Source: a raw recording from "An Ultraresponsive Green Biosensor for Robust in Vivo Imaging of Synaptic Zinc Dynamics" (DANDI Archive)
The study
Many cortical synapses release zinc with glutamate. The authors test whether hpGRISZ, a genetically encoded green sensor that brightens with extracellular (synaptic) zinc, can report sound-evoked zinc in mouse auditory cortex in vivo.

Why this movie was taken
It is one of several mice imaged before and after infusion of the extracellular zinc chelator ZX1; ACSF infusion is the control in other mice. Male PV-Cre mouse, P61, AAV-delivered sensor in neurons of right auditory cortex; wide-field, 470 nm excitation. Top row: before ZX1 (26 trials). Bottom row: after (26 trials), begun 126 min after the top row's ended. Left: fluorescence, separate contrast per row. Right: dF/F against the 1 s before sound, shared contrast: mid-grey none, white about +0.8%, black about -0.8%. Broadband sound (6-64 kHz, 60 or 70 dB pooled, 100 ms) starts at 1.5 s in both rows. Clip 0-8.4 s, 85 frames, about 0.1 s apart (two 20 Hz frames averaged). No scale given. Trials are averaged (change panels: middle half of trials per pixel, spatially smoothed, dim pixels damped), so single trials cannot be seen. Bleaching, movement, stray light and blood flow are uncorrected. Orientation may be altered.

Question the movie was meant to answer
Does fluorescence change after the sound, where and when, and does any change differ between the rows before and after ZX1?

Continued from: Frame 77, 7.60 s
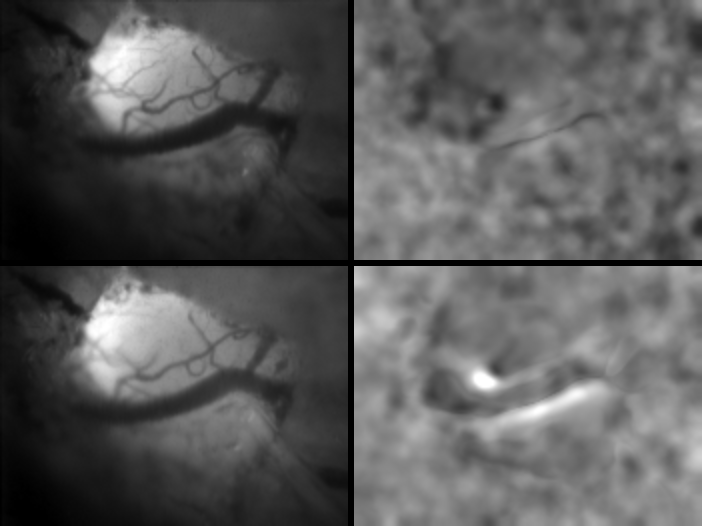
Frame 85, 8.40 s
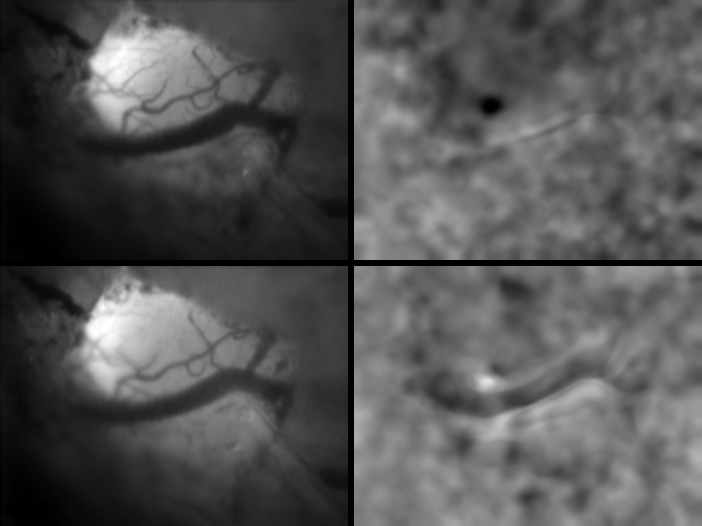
Auditory cortex ends the clip without a second zinc response, 6.9 s after sound onset. After ZX1, cortex away from the vessels is near zero. Before ZX1, the bright patch is still about 0.3% below its pre-sound level and the responsive tissue slightly below, perhaps from bleaching or lingering blood.

Before ZX1, the small vessel's bend keeps darkening from 7.7 s, eases briefly at 7.9 s, deepens by 8.0 s and stays dark. This rebuilds over about half a second, and sideways movement does not reproduce it, so local filling with blood or a small change in that vessel is likelier than a shift of the brain. The light strip along the large vessel returns from 7.7 s and thins by 8.4 s, again without wider cortical activation.

After ZX1, the vessel's interior is almost neutral at 7.9 s, darkest at 8.3 s and weaker at 8.4 s, while the bend's bright spot shrinks. The vessel's displacement follows the same course with no narrowing, so movement explains these reversals.

Overall, the one organised response, from 1.6 s to about 3.5 s, was weaker and shorter after ZX1. That fits zinc capture, but without this mouse's own ACSF control, time, cortical state and blood flow remain alternatives.

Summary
Sound reaches auditory cortex through the thalamus. From other work, many intracortical glutamatergic terminals, and some thalamic ones (PMC10256168), co-release zinc, which hpGRISZ should report. Before ZX1, cortex was near zero before sound at 1.5 s. By 1.6 s, tissue toward the large vessel's branching end had begun to rise, as a slight vessel shift suggested that the animal also twitched. The rise reached 0.4% at 2.0 s, held near 0.6% at 2.1-2.7 s (core nearing +0.8%), halved by about 3.1 s and was gone by about 3.6 s. After ZX1, the same territory reached only about 0.25% at 2.2-2.3 s and about 0.1% from 2.8 s. Prolonged recurrent firing, slow zinc clearance or slow sensor unbinding could stretch a 100 ms sound into this response. Before ZX1, a slower dimming began about 1 s after the sound, deepest at about 3.7 s and strongest around the bright cortex's margin. It fits added blood, and probably cut the zinc signal short. After ZX1, the large vessel instead shifted sideways, without changing width. No convincing second cortical response appeared.

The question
Partly. Fluorescence clearly rises after sound before ZX1, on both sides of the large vessel near its branching end; 2.0-3.0 s shows this best, against flat cortex at 0-1.4 s. After ZX1, the rise is about a quarter as large over 1.7-2.9 s and shorter (compare rows at 2.2 and 2.7-2.8 s). The difference is gone by about 3.6 s and slightly reversed at 4.0-4.5 s, probably because blood dims the upper row more. The early reduction fits zinc capture, and three other ZX1 mice with a readable rise kept roughly 30-60% of it. It does not prove it: over two hours between recordings, movement that differs between sessions, uncorrected bleaching and blood flow, and ZX1 itself weakens principal-neuron responses (PMC5876454). The one ACSF mouse compared rose too weakly before infusion, under 0.2%, to serve as a control, and its rise was also absent afterwards. The residual rise could be uncaptured zinc or autofluorescence. The vessel signals at 3.6, 5.7 and 8.4 s should not be counted as zinc.

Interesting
1. Cortex responds in separate patches, strongest away from the brightest expression (2.2 s before ZX1), with a weaker patch near the branching end after ZX1. These could be distinct auditory fields. Confidence is moderate for the offset, low for separate fields, because vessels and scatter divide the signal. Tone mapping plus a zinc-insensitive sensor would test it.

2. The rise before ZX1 is still at half height about 1.5 s after the sound ends. I am fairly sure of this, unsure of the cause, and later blood dimming may hide a longer tail. Repeating it in ZnT3-knockout mice, alongside a fast glutamate or calcium sensor, measured sensor off-rates and haemoglobin correction, would separate zinc, firing and sensor kinetics.

3. The small vessel's bend changes oppositely between rows at 3.6 and 8.4 s, dark before ZX1 and bright after. Before ZX1 it darkens and recovers with the surrounding ring and the whole field but not with brain position, so blood is likelier, with moderate confidence; after ZX1 local vessel movement explains at least part of it. If real, weaker blood dimming after ZX1 would hint that the network itself responded less. Body video, image registration and haemoglobin reflectance imaging would distinguish them.

